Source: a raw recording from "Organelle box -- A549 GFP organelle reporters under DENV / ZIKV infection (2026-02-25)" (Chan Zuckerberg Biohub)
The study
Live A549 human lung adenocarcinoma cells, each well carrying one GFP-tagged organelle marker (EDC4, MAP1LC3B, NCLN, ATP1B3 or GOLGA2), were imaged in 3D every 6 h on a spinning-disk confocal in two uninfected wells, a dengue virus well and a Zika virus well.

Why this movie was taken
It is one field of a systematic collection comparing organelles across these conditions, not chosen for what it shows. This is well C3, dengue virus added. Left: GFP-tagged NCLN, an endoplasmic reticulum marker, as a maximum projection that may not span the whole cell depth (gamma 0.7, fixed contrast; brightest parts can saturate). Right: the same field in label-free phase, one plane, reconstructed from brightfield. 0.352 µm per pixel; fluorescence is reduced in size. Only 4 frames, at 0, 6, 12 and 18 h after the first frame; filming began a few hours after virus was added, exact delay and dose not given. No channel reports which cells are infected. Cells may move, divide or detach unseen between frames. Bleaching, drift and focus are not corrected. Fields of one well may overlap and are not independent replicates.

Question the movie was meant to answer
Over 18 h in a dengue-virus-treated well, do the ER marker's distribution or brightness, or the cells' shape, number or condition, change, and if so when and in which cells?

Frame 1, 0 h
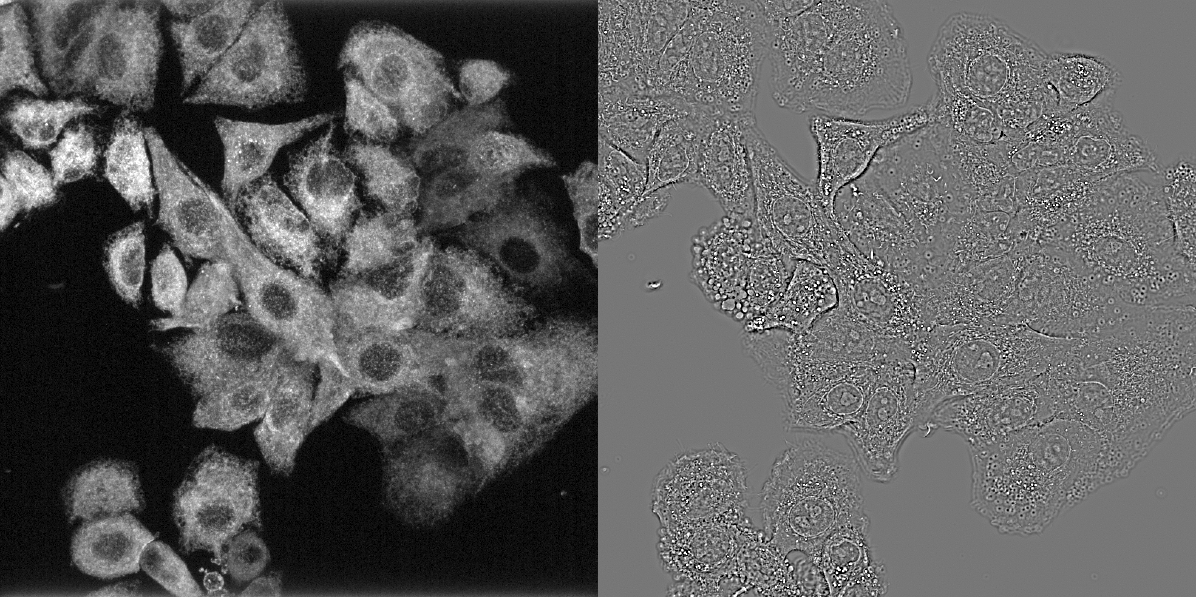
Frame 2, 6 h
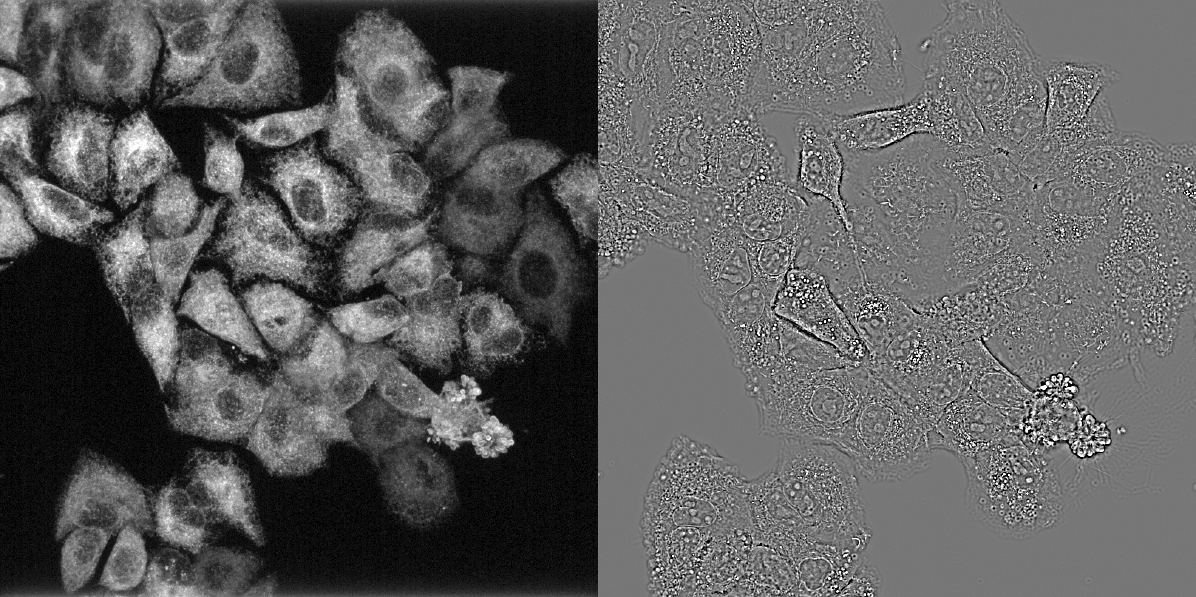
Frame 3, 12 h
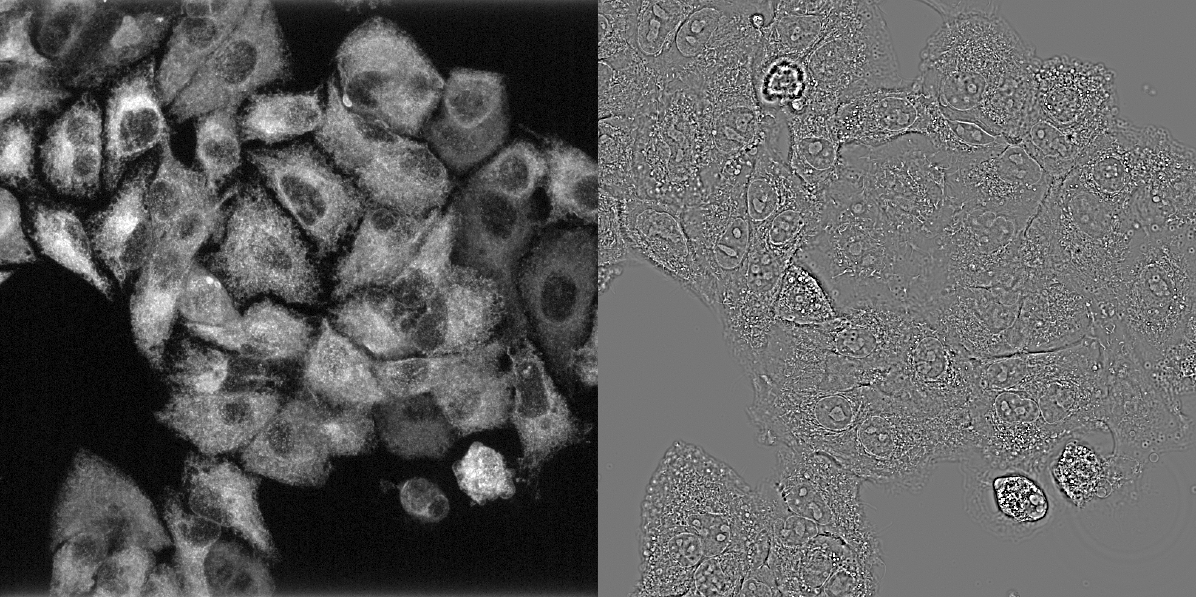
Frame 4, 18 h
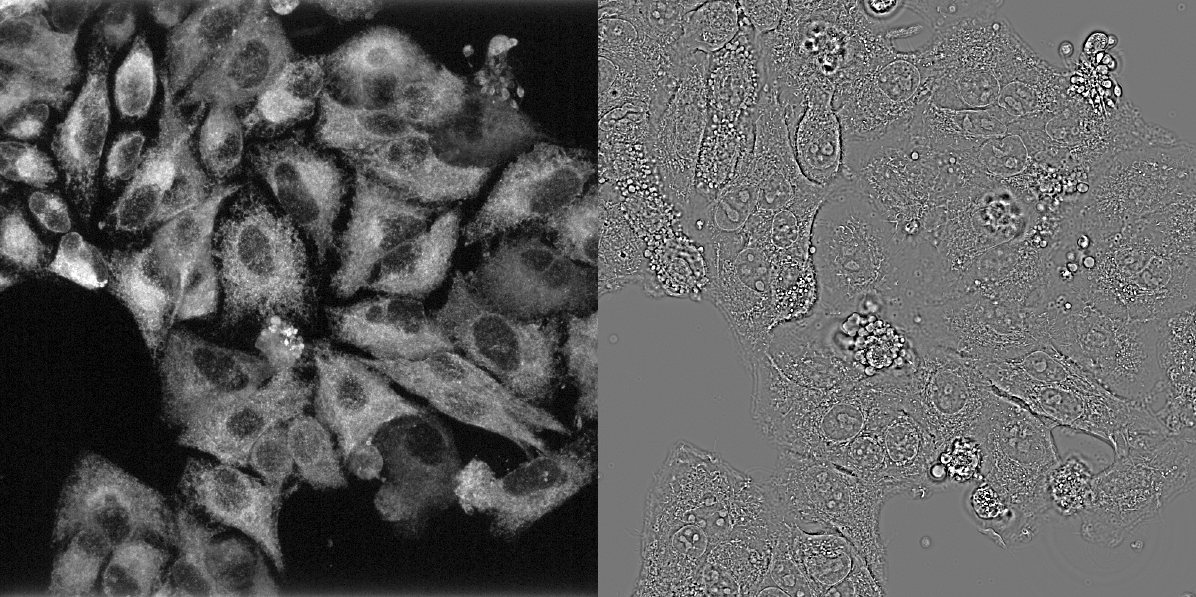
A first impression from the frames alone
A cluster of neighbouring cells shares an NCLN cap and a thin perinuclear rim. At 18 h several adjacent cells hold NCLN in one dense patch beside or over the nucleus. The rest of the nucleus is traced only by a thin rim, and little reticulum is left outward. In the smallest ovals the NCLN footprint is barely larger than the nucleus, and the margin cell also has bright puncta at its edge. Cells in this region at 12 h mostly had a broader meshwork. Dengue concentrates ER near the nucleus in other work, and local spread could produce such a cluster. Crowding, contraction or a shared clone could produce it too.

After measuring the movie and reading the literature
Bunched-up ER in blistered cells at 18 h
In one dengue-treated field at 18 h several neighbouring cells have their ER bunched beside the nucleus, and five of the ten examined are contracted cells covered in round vesicles; both features are also seen in some uninfected cells, so this cluster cannot be assigned to infection.

First, what cannot be settled: no channel marks infection, so whether these cells are infected is untested, and blinded scoring matched for cell area and density was not done.

The cluster is visible. At 18 h about eight to ten neighbouring cells at the left edge hold the ER marker NCLN in a dense patch by the nucleus, several with a thin nuclear rim. Two well-outlined ovals have NCLN footprints of 112 and 132 µm².

It is not one uniform state. In phase, 5 of 9 measured cells, including these ovals and the margin cell, carry a collar of round vesicles over and outside the NCLN contour; 2 of 9 lack it and 2 are intermediate. I read the collared cells as contracted, probably blebbing; droplets or vacuoles are not excluded. The others are compact cells with one-sided ER.

Neither element requires virus. Dense juxtanuclear NCLN patches occur in 2 of 3 uninfected fields at 18 h. Two uninfected cells, both in one field, carry a similar collar, although their NCLN footprints are visibly larger than the ovals'. The collared state may be transient: two collared cells at this margin at 0 h give way to flat cells by 6 h, and one uninfected collared cell at 12 h to a spread cell at 18 h. Those are three candidates, with identity inferred.

Timing differs from the claim. Patches in this movie rise between 0 and 6 h, not at 18 h.

Evidence against an entirely ordinary reading is real. From 6 to 18 h, 3 of 3 virus-treated fields had more patches per area (5.7-11.5) than 3 of 3 uninfected fields (0.5-4.8), overlapping at 0 h. Comparing fields of similar foreground coverage reduces but does not remove this. Phase vesicles, debris included, were also commoner at 18 h (135-172 against 57-92). No uninfected field has five collared cells together. But there is one well per virus and fields are not independent. The direction fits published flavivirus work: one-sided ER clustering in A549 with WNV and ZIKV (PMC13288479) and perinuclear ER concentration with ZIKV and DENV (PMC10754076).

The maximum projection can exaggerate caps and brightness in tall cells, but not create the phase vesicles.

Commitment: compact-cell ER asymmetry plus contraction, about 55%; viral ER concentration contributing in some cells, about 30%; early cytopathic contraction, about 30%, overlapping both. Local spread is untested and under 10%. Staining for viral antigen, scoring collared and uncollared cells separately at matched area, would decide.

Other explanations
(a) Viral perinuclear ER concentration contributes to caps in some of these cells: about 30%. FOR: patches per 1e5 px at 0/6/12/18 h were DENV_4 2.8/9.8/8.7/7.6, DENV_8 1.6/6.6/6.6/5.7, ZIKV_3 3.9/9.5/10.1/11.5, against uninfected1_4 1.6/3.2/1.6/0.5, uninfected1_5 3.6/2.6/2.3/4.8, uninfected2_8 3.0/2.7/2.7/3.4. Foreground coverage alone does not remove it: at 0.52-0.65 coverage DENV_8 after 0 h gives 5.7-6.6, uninfected fields 0.5-3.4; at about 0.70, DENV_4 7.6, uninfected1_5 4.8. AGAINST: one well per virus; fields are not independent; coverage is not cell density; caps occur without virus; no antigen; the threshold was not blinded.
(b) Early cytopathic contraction before death, about 30%, overlapping with both. FOR: rounded blebbed corpses in DENV and ZIKV fields at 12-18 h; bright phase vesicles per 1e5 px at 18 h 172, 144, 135 against 57, 88, 92, though debris is included. AGAINST: collared uninfected cells; 0 h site looks recovered at 6 h.
(c) Local viral spread producing the cluster: under 10%, untested.
(d) Shared clone: about 10%, untested.
(e) Projection or display alone: under 5%. The maximum projection can make tall, contracted cells look brighter and can lay ER above or below the nucleus over it, inflating a cap; it cannot explain the vesicles seen independently in the phase plane. Reduced size, gamma and 6 h sampling could hide faint peripheral ER and the order of events.

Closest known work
Nearest opened: PMC13288479 (passages): in A549, WNV and ZIKV replication vesicles and some ER cluster on one side of the nucleus; mock calnexin symmetric. Same: cell line, asymmetry. Differs: not DENV, antigen-verified; here NCLN is asymmetric in some uninfected A549 cells.
PMC10754076 (passages): ZIKV, and DENV in its supplement, concentrate ER into 50-300 µm² perinuclear clusters rising from 16 hpi. Differs: viral staining, HeLa in the passages read, other ER reporter.
PMC7817837 (passages): bleb expansion and retraction in DLD1 cells; does not settle whether ER is excluded from blebs.
Not opened, abstracts only: PMC7708840, PMC11915877; PMC10778383, blebbing in a subset of cultured HT1080 cells.
Left as new: only the coincidence of a small NCLN footprint and vesicle collar in five adjacent cells of one field.

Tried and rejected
First dead-cell filter (phase SD under 20) removed nearly every patch in every movie, so its filtered counts were discarded. The second filter (texture under 40) was chosen after seeing the data and may remove living collared cells; unfiltered 18 h patch counts are 27, 16, 35 (DENV_4, DENV_8, ZIKV_3) against 1, 14, 9 (uninfected1_4, 1_5, 2_8), again higher with virus. Whole-field CV and p95/p50 do not clearly separate conditions. Brightest-quarter share did not discriminate. Automatic registration was unreliable. Vesicle detection also picks up nucleoli and debris. No blind scoring, no statistical test of clustering and no measured footprint for the uninfected collared cells.

